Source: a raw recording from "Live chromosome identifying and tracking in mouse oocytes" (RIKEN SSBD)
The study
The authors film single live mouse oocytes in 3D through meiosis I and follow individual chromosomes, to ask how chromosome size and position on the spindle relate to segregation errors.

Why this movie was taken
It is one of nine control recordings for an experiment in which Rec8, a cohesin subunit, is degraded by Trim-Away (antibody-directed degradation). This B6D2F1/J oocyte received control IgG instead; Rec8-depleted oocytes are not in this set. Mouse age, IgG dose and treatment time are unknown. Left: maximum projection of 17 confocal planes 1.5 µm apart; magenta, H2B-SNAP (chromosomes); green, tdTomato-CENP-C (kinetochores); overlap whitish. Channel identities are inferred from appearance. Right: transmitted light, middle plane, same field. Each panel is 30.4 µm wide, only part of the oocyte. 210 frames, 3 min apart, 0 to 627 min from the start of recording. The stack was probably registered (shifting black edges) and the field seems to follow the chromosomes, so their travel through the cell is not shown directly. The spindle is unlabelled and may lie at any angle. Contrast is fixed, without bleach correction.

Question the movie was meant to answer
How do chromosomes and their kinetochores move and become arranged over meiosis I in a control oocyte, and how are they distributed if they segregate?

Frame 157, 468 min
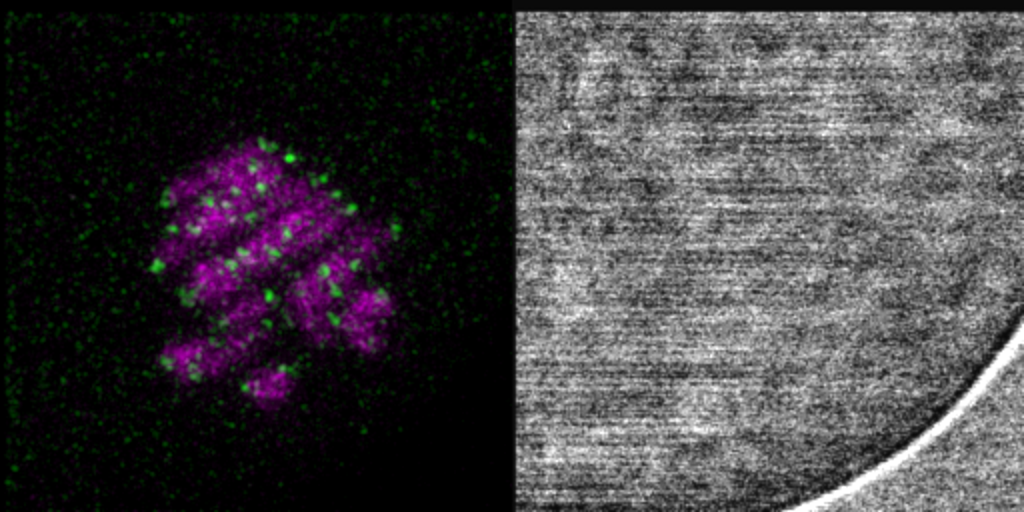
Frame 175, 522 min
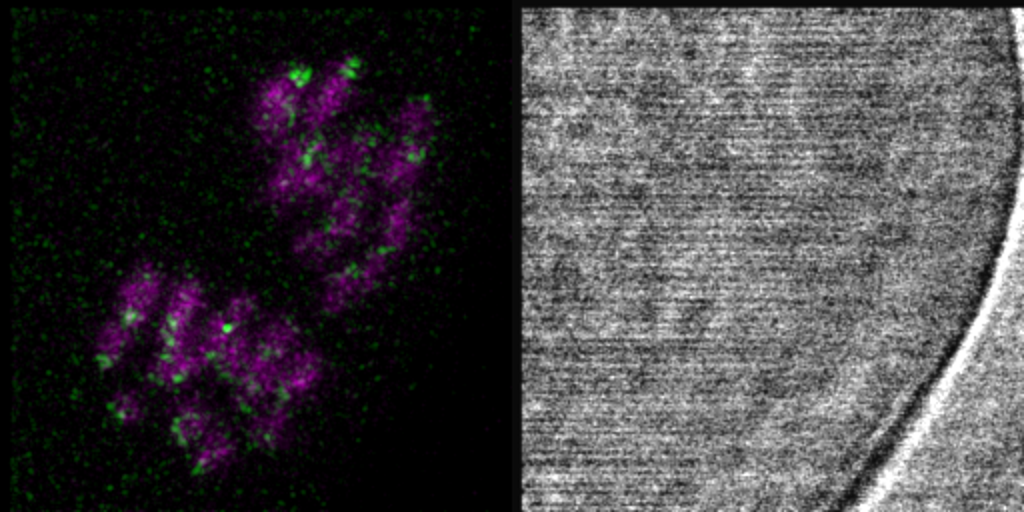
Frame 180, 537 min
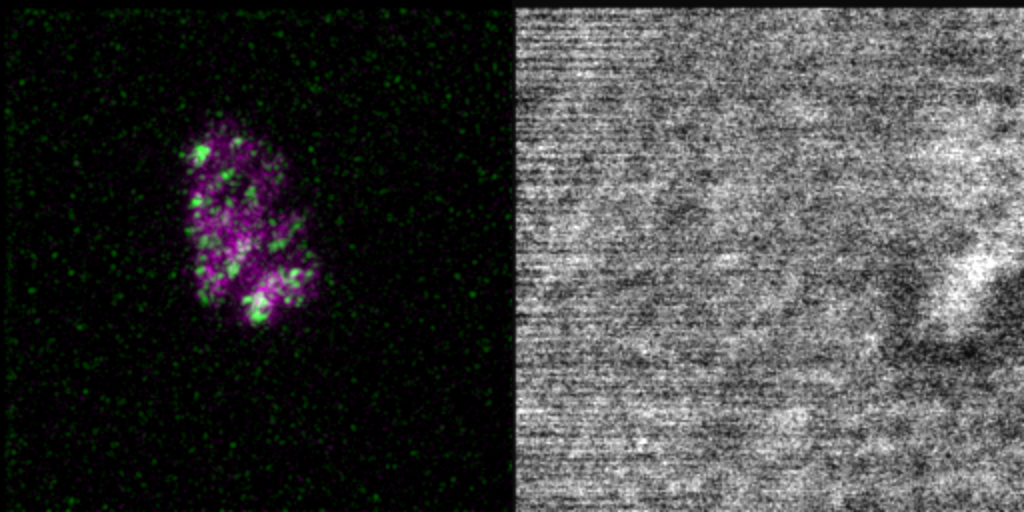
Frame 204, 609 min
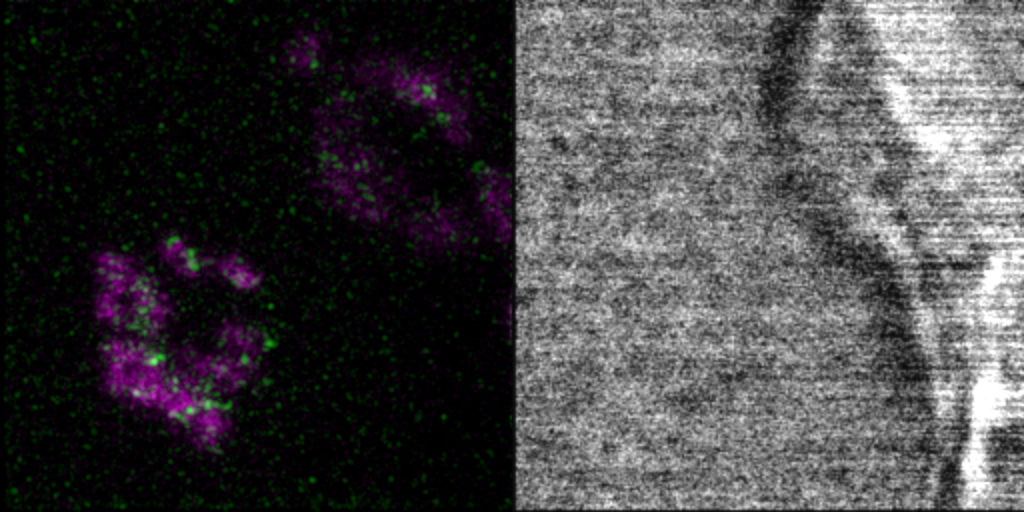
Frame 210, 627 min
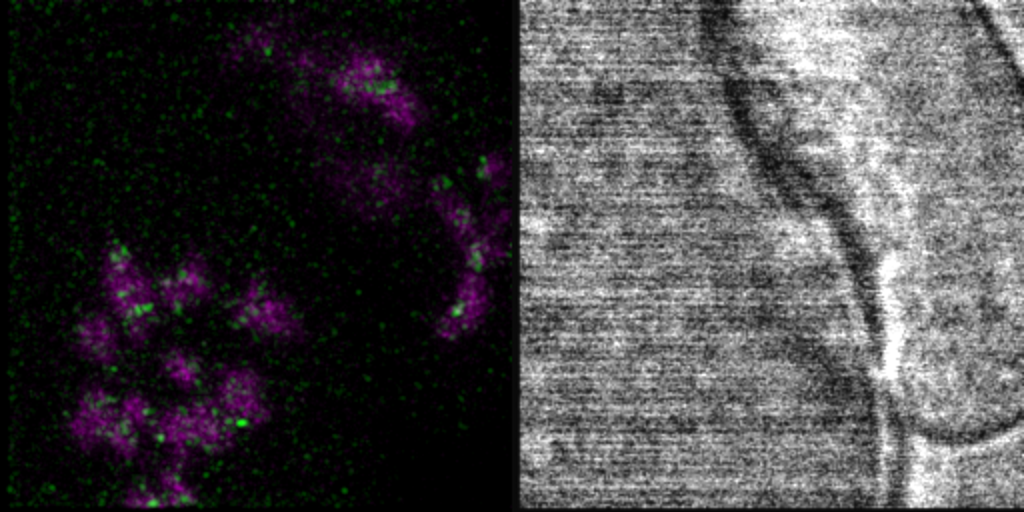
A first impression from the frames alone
Tagged CENP-C coats chromatin at both edges of M phase and leaves it in between. Seen: CENP-C speckles the whole chromatin at 9-33 min. By metaphase it is mostly discrete foci (e.g. 393-468 min). It covers the retained set again from about 528-537 min, strongly at 555-573 min, then thins by 609 min as the set opens. The late rise shows that unbleached tagged CENP-C was still available, so the metaphase loss was not simply bleaching. Inference: a soluble pool binds non-centromeric chromatin whenever Cdk1 activity is low or still rising. The dip at 24 min and return at 33 min do not fit a simple Cdk1 ramp and need their own explanation. Compaction and depth could exaggerate the late rise, but H2B in the set does not rise to match.

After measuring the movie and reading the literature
Tagged kinetochore protein coats egg chromosomes twice
In all four filmed mouse oocytes a tagged centromere protein spread over whole chromosomes within about 15 minutes of the nucleus opening and later faded to leave centromere dots; in the three that divided it covered the chromosomes again for about 70 minutes.

What cannot be tested comes first: Cdk1 activity, endogenous CENP-C and raw stacks are absent, so only the behaviour of a tagged protein in projections is shown.

Before the nucleus opens, tagged CENP-C marks bright centromeres within a faint nuclear haze; chromatin between them is dark. The haze vanishes within one 3-min frame in 4 of 4 control oocytes, and 12-15 min later green on the arms peaks, at 0.53-0.80 per H2B against 0.13-0.17 in metaphase. Half is gone in 51-63 min in three oocytes and 12 min in the fourth. Matched for area and H2B, early arms are 2.2-5.6 times greener in all 26 printed frames, although main supplies only two.

After anaphase I the arms turn green again in 3 of 3 dividing oocytes, for 69-75 min above half-height. The one oocyte that did not divide stayed dark. The sets are tightly packed then, so I tested that. Against metaphase frames with equal H2B brightness, 29 of 29 late frames have higher ratios. Artificial packing of uncoated sets from two oocytes reaches 0.14-0.35, the real sets 0.46-0.62. Projection and packing therefore inflate the late coat but do not make all of it. Faint green is clipped to zero (37-69% of pixels), which the simulation cannot undo.

The first reader's observation stands. The interpretation is partly supported. The soluble pool is visible before breakdown, and late recovery excludes simple bleaching. But intact-nucleus chromatin, where Cdk1 should be lowest, is uncoated, so low Cdk1 alone fails: exposure to cytoplasm or another change at breakdown is needed. Also against a neat cycle, some falling late frames are as green as rising ones, and foci dim, rather than brighten, as arms lose signal, so delivery to kinetochores is not shown. The 24-min dip is mainly a sharp peak with a shoulder, paralleled by H2B.

Published work supplies a plausible gate: CDK1 rises gradually in mouse oocytes (PMC6416240), no nucleus re-forms between divisions (PMC12436617), CENP-C binds DNA without sequence preference (PMC11879092) and CDK1 favours its CENP-A binding (PMC8942963). The nearest paper opened, PMC4507009, used an mRNA-injected CENP-C probe at this stage with peak-enhanced, background-subtracted kinetochores; the passages read do not mention a coat. Excess probe binding DNA remains a strong contributor. What is left as new is two timed episodes of arm signal, in four and three oocytes. Endogenous staining 15 min after breakdown and 45 min after anaphase, plus Cdk1 inhibition in metaphase, would settle it.

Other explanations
1. Bleaching explains dark metaphase arms. Against: arms recover after anaphase in 3 of 3. <5%.
2. H2B bleed-through. Against: G/R changes about 3- to 6-fold; metaphase arm G/R of 0.12-0.18 is its ceiling. <3%.
3. Packing, depth, top-hat or zero-clipped display. For: late peak coincides with greatest compaction; simulated packing reaches 0.35; the simulation cannot restore signal already clipped to zero. Against: early match; 29 of 29 equal-H2B late frames; real late 0.46-0.62. As whole cause of the late coat about 10%, of the early coat <5%; a real contributor to late height.
4. Excess exogenous CENP-C on DNA. For: probe probably injected; known DNA binding. Does not by itself explain timing. Part of the answer about 60%; compatible with the best explanation.
5. Chromatin or surface change gates binding (competitor lost at breakdown, clustering after anaphase). For: uncoated GV chromatin; late loss coincides with set opening. Against: nothing direct; no rim seen. About 35%.
6. New probe translation after anaphase. Cannot be measured; against: reversal with set opening. About 5%.

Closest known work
NEAREST: PMC4507009 (opened, CENP-C passages only): BDF1 mouse oocytes with 2mEGFP-CENP-C and H2B-mCherry through meiosis I. Same stage and type of probe; differs: passages concern kinetochore tracking, signals were peak-enhanced and background-subtracted (would hide a coat), no coating mentioned. Left as new: the two timed episodes of arm signal in the tagged protein.
PMC8942963 (opened, passages): endogenous-locus CENP-C in chicken cells, mobile in interphase, immobile in mitosis, CDK1-site dependent. Differs: somatic centromeres, no chromosome coat in passages.
PMC11879092 (opened, passages): plant KNL2/CENP-C sequence-independent DNA binding; no cell-cycle coat in passages.
PMC10721191 (opened, passages): fly oocytes, CENP-C on arms when CID is over-expressed; here no CENP-A manipulation and the signal is reversible.
PMC6416240 (opened, passages): CDK1 rises gradually; no CENP-C in passages.
PMC12436617 (opened, passages): no nucleus between divisions.
PMC12618256 (opened): no CENP-C match.
Watanabe 2019, Ariyoshi 2021: seen only as citations, not opened.

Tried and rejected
Bleed-through, bleaching, repeated frames and saturation as full explanations. Compaction as full explanation, by equal-H2B matching and simulated packing; kept as partial. Perichromosomal rim: green rises inward much like H2B. Transfer from arms to foci: foci dim rather than brighten. Retained v polar-body difference: main f203-210 polar set lower (0.17-0.23 v 0.33-0.39) but dimmer and clipped, other2 inconsistent. The 24-min dip as a separate event. Frames main f176-178 and other3 f148-154 are weak for onset timing because of re-centring or depth.

